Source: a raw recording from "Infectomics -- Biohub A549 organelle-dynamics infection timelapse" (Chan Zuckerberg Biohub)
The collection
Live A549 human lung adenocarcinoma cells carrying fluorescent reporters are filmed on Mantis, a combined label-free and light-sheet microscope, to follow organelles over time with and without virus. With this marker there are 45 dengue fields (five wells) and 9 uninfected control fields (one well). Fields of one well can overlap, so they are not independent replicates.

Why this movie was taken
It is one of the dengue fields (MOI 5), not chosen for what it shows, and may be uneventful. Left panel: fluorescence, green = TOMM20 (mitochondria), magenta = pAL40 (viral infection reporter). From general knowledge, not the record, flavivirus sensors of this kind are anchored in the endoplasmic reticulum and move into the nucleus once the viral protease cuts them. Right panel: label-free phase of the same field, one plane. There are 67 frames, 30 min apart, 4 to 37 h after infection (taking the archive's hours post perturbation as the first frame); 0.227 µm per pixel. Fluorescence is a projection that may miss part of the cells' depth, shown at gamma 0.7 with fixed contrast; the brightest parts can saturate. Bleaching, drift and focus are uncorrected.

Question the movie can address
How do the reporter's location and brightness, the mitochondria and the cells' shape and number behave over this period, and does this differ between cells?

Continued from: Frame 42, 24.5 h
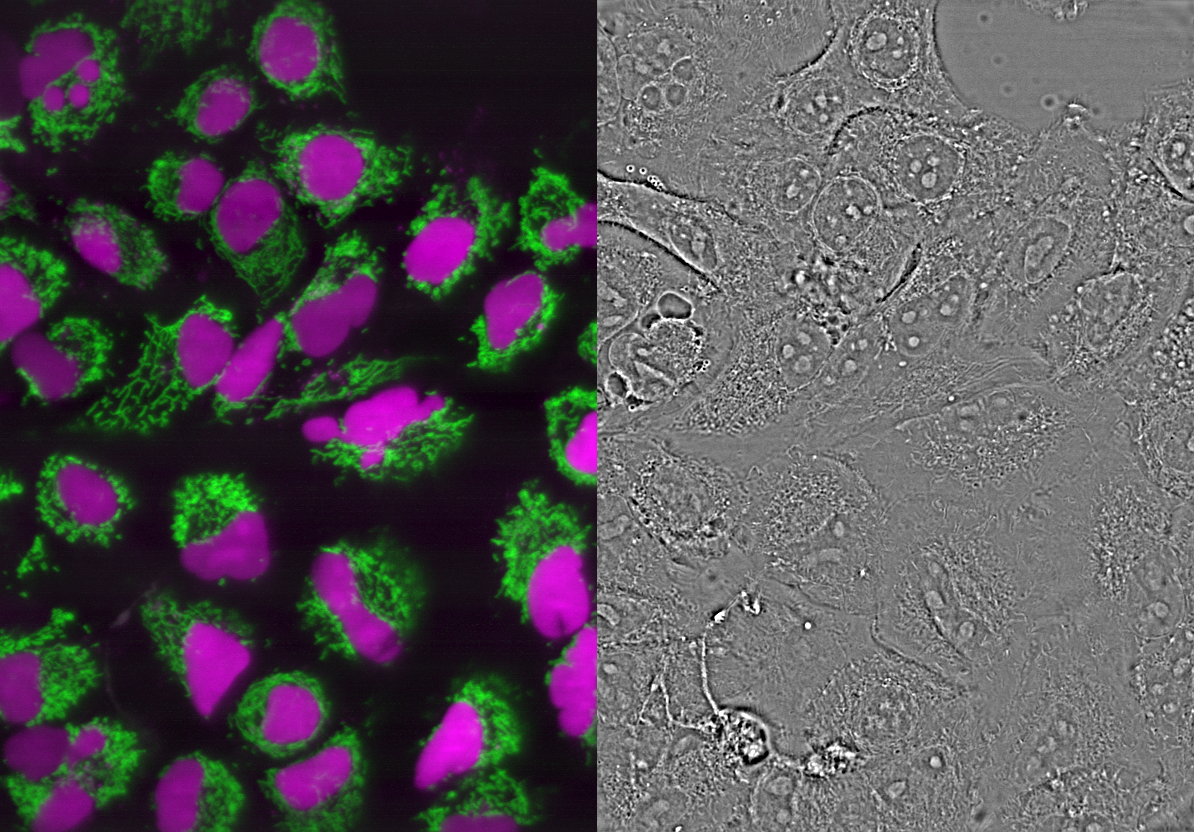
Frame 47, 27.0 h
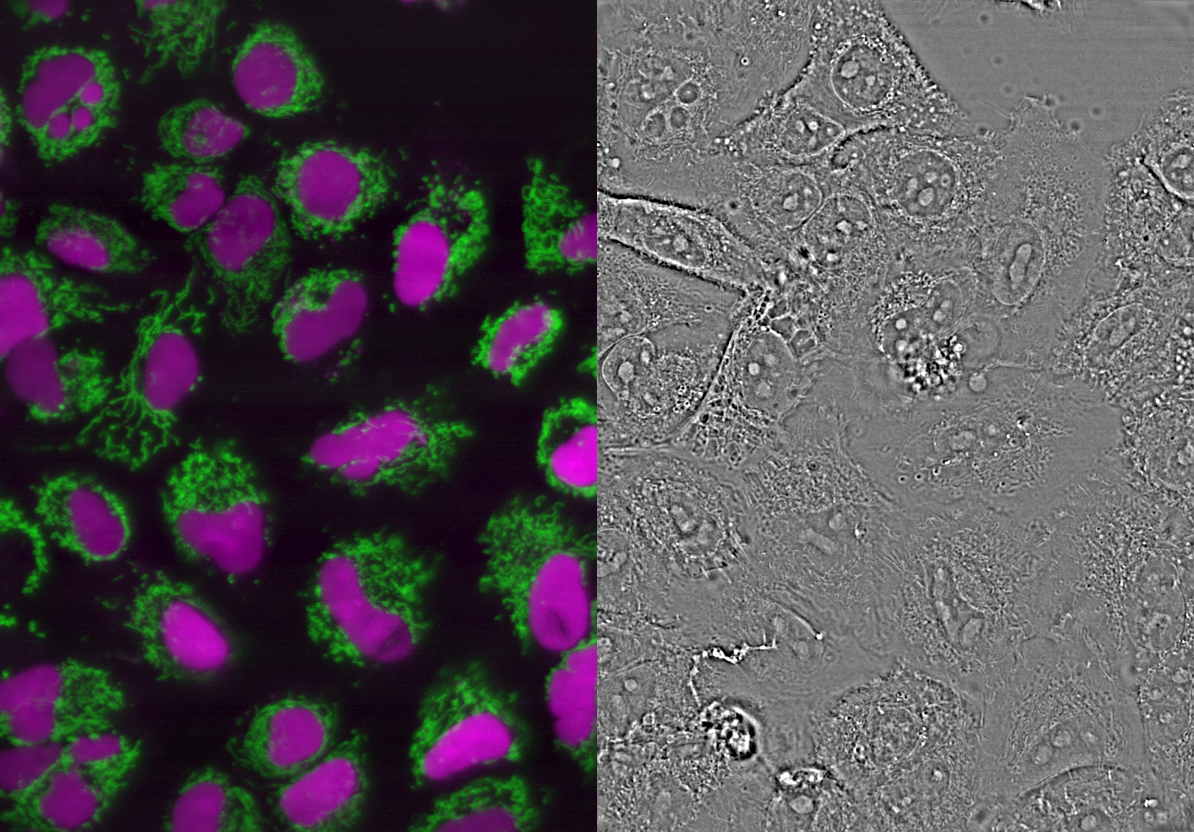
A third A549 cell dies, again probably by apoptosis. This narrow cell still has a pAL40-filled nucleus at 25.5 h, and the long parallel mitochondria beside it were probably its own. By 26.0 h both are gone, and a blebbed mass with faint TOMM20 and pAL40 remnants lies beside its upper neighbour. Thin processes extend from the mass at 26.5 h, perhaps retraction fibres or apoptopodia, and fluorescence fades further by 27.0 h. Its pAL40 was long since nuclear, with no further rise at the end, so dengue is a plausible cause but is not shown by the reporter.

The left-hand neighbour narrows and becomes foamy in phase from 25.0 h; its mitochondria draw out into long threads while its nucleus stays intact. Vacuolation or contraction under tension could explain this.

The left-edge cell loses its large vacuoles by 25.5 h, so they did not last, favouring macropinocytosis over stable viral vacuolation. The very bright central nucleus reabsorbs its nearly separate body, re-forms lobes, then smooths by 27.0 h, so that body was probably still connected. Survivors' nuclear pAL40 begins to dim slightly, perhaps from bleaching.

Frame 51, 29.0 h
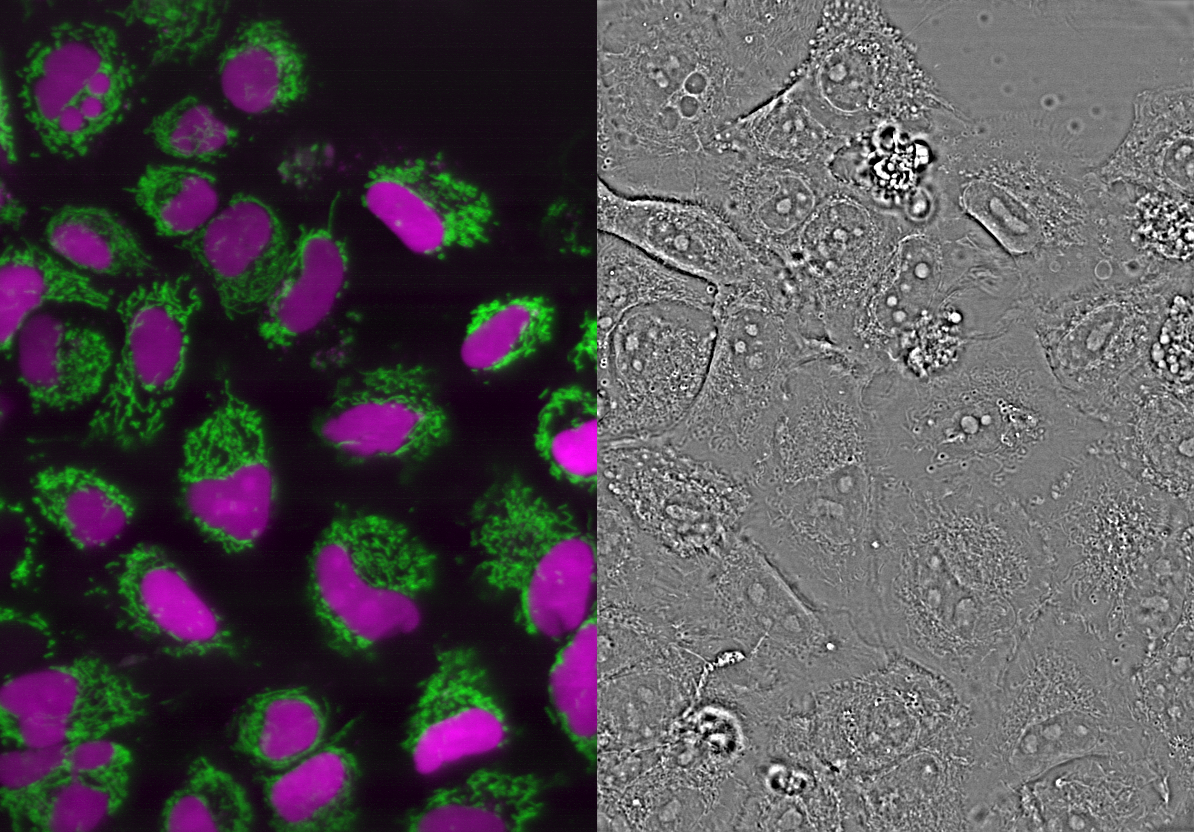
Two more A549 cells die almost together, again probably by apoptosis, so losses are becoming more frequent and pass the three seen before. The upper-centre cell, flat and networked at 27.0 h, has contracted into blebs on retraction fibres by 27.5 h. Its nucleus is much smaller but still holds pAL40 inside a collar of fragmented mitochondria, so nuclear shrinkage comes before reporter loss. By 28.0 h pAL40 lies in separate bodies, and both reporters then fade. A right-edge cell rounds by 27.5 h, blebs by 28.0 h amid diffuse haze, perhaps leaked reporter, and is nearly dark by 29.0 h. The upper-centre cell had moved its pAL40 into the nucleus between about 8 and 14 h, some 14 h before it died, with no new rise at the end. Death this long after the shift makes later-stage dengue damage plausible but does not prove it.

The foamy left-hand cell recovers: its phase texture clears and its long mitochondrial threads shorten, favouring reversible vacuolation or tension. The kidney-shaped nucleus elongates as its cell narrows. Most survivors keep TOMM20 networks, with nuclear pAL40 dimming gradually and no division evident.

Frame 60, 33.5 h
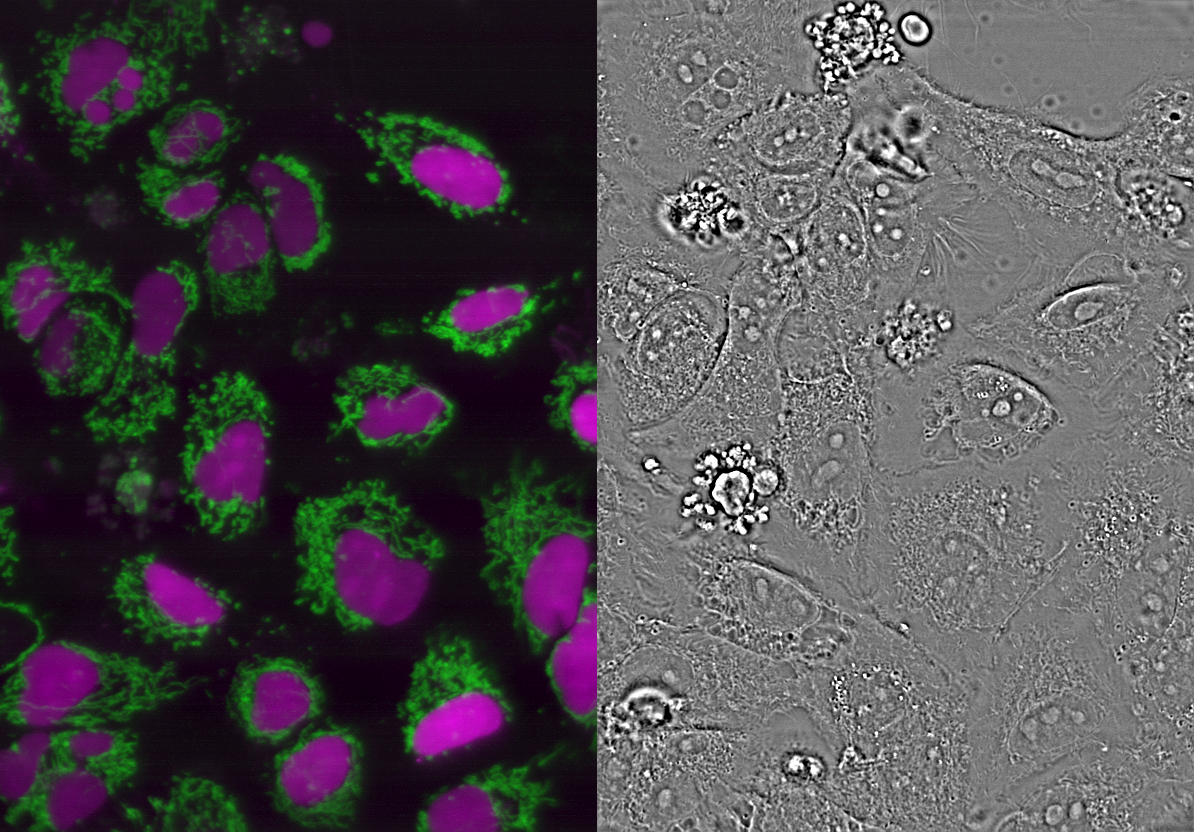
A549 cell loss accelerates, with three more cells dying, probably by apoptosis, and bringing the tally to eight. The upper cell beside the open area is networked at 30.0 h and blebbed by 30.5 h. A narrow left-hand cell follows by 31.0 h, and a granular lower-left cell between 32.0 and 32.5 h. Flat shape gives way to blebs within about an hour or less, leaving TOMM20 debris and, in the first two, a rounded pAL40 body, perhaps a nuclear fragment or trapped reporter.

All three had pAL40-filled nuclei, and the first had shifted its reporter by about 10 h, but none brightened just before death and several very bright cells survive. Nuclear signal fades slowly in survivors, including the kidney-shaped nucleus, perhaps through bleaching, flattening or dilution.

Some cells show stress they survive. The cell touching the first death is ringed by large vacuoles at 30.0 h, its nucleus crumpled, then loses them by 32.0 h with a smooth nucleus and intact threads. A lower-edge cell becomes similarly honeycombed. Macropinocytosis, uptake of debris or viral membrane disturbance could cause this.

Survivors keep threaded mitochondria. The very bright upper-right cell elongates along the open area, probably migrating, while the lower-central nucleus shortens from a curved rod into a notched oval, another reversible deformation. No division is evident.

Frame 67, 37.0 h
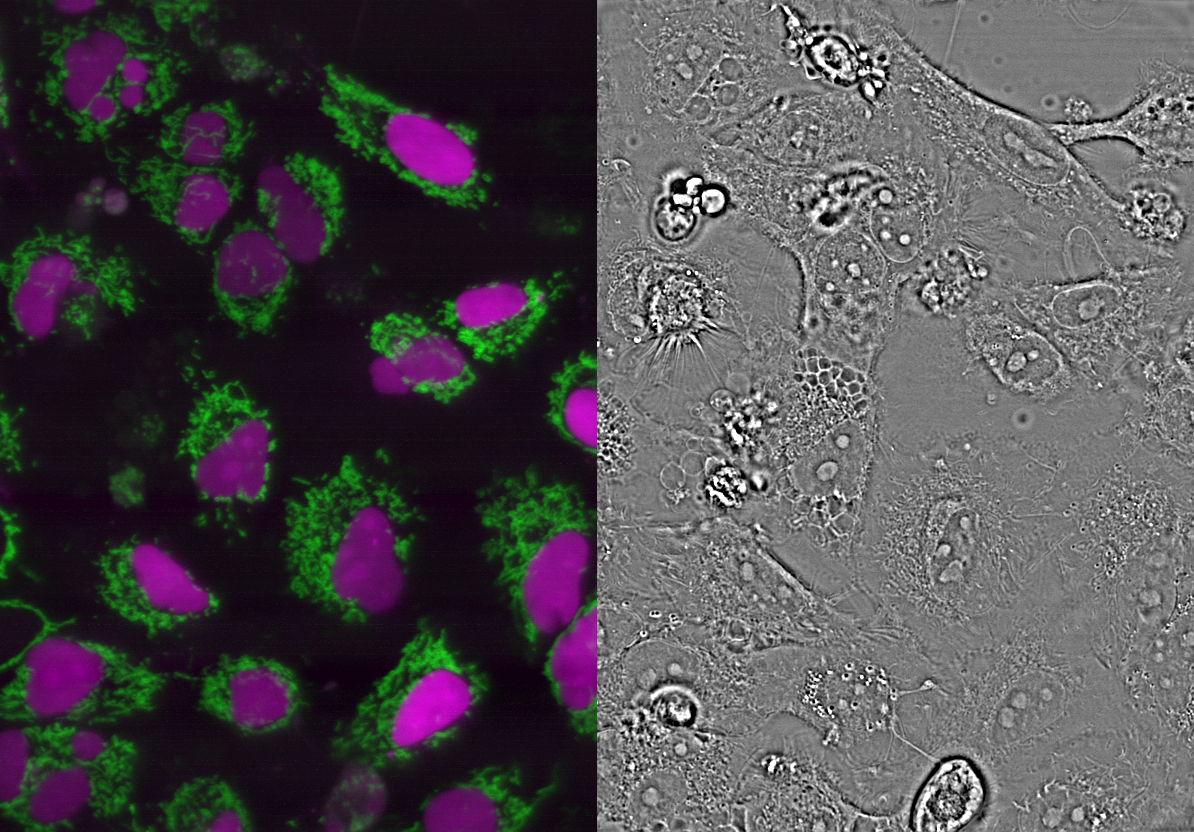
A549 cell loss continues, with two more probable apoptotic deaths bringing the tally to ten. A left-hand cell with a pAL40-filled nucleus at 34.0 h is blebbed debris by 34.5 h. A lower cell, flat at 35.0 h, has blebs and separate pAL40 bodies by 36.0 h, then becomes a smooth, dim oval by 37.0 h, perhaps swelling in secondary necrosis. A left-hand neighbour contracts onto retraction fibres at 37.0 h, its reporters dim; death or mitosis is unresolved.

One cell left of centre fills with honeycomb vacuoles by 36.0 h while keeping its nucleus and TOMM20 threads. Macropinocytosis, stress or viral membrane disturbance could explain this. A migrating cell right of centre pushes out a pAL40-filled nuclear lobe at 37.0 h, again suggesting a weak lamina.

Survivors keep pAL40 almost wholly nuclear, though dimmer than before, and bright cells survive. Uninfected fields filmed alongside do not accumulate refractile debris like this, whereas other dengue wells do. Late loss therefore goes with the infected condition more than with culture or imaging alone, although all uninfected fields come from one well.

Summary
These dengue-exposed A549 cells first moved pAL40 from cytoplasm to nucleus while still dividing, then began dying, and most survivors kept mitochondrial networks. At 4 h, pAL40 lay around the nuclei, which were about half as bright as the cytoplasm. In six non-dividing cells followed closely, nuclear signal rose 2.6- to 4.4-fold by 12 h while the cytoplasm faded. Nucleus passed cytoplasm at about 7 to 9 h and exceeded it five- to ninefold by 12 h. By 16.5 h this held in nearly every cell; the signal then levelled off and slowly dimmed. If pAL40 is an ER-anchored protease sensor, this is the shift expected from NS2B-NS3 cleavage, and its timing matches another such sensor, which began near 8 h [PMC9640912].

Divisions ran from about 4.5 to 22.5 h. Mitochondria fragmented, both daughters inherited them, and nuclear pAL40 dispersed and then returned, consistent with re-import. From 19 h cells contracted, blebbed and lost both reporters, probably by apoptosis; I counted ten such deaths by 37 h, and no clear division after 23 h. TOMM20 dimmed, probably partly by bleaching, and threads thinned or lengthened in some survivors without general collapse, while nuclei repeatedly changed shape.

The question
The movie and its controls answer much of this. pAL40 moved into nearly all nuclei between about 7 and 16.5 h, at different times and strengths; one cell right of centre lagged to beyond 13 h. It stayed nuclear to 37 h, when nuclei were about a third dimmer than at 16.5 h. In three uninfected fields cytoplasmic pAL40 also faded but stayed brighter than the nuclei to 37 h, whereas two other dengue wells shifted like this one. The shift therefore goes with infection, though all control fields share one well. Mitochondria stayed networked outside mitosis and death. Visible cells rose from roughly 20 at 4 h to 30 at 24.5 h, then fell to the low twenties at 37 h, although migration contributes. Refractile, blebbed material built up late here and in the other dengue wells but not in the controls, so the losses probably also go with infection. Dying cells had already shifted, but so had survivors, and no further rise announced death.

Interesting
1. Interphase nuclei lobed and smoothed repeatedly, most strikingly in the very bright central cell (16.5–27 h); another cell leaked pAL40 through its whole cytoplasm at 23 h and regained it by 23.5 h. A soft lamina under cytoskeletal force could explain this. I am confident of the reversibility, fairly so of rupture, although it rests on one frame. Lamin and cGAS imaging, with actomyosin or microtubule inhibition, would test it.

2. The upper-left cell kept small bodies beside its nucleus, visible as gaps ringed by mitochondria from the first frames and filled with pAL40 from about 10 h to 37 h. They could be micronuclei with import-competent envelopes, or nuclear lobes. Their persistence is fairly certain, their identity is not, and they predate the reporter shift. DNA and lamin staining in three dimensions would distinguish them.

3. Nearly all cells shifted pAL40 but only some died, often many hours later. The first four measurable deaths were in cells with above-median nuclear signal, later ones were mixed, and the very brightest cells survived. Infection timing, stress responses or neighbours' signals may decide who dies. Confidence is low with ten deaths. Viral RNA or NS3 staining, caspase reporters and an uncleavable sensor would test this.

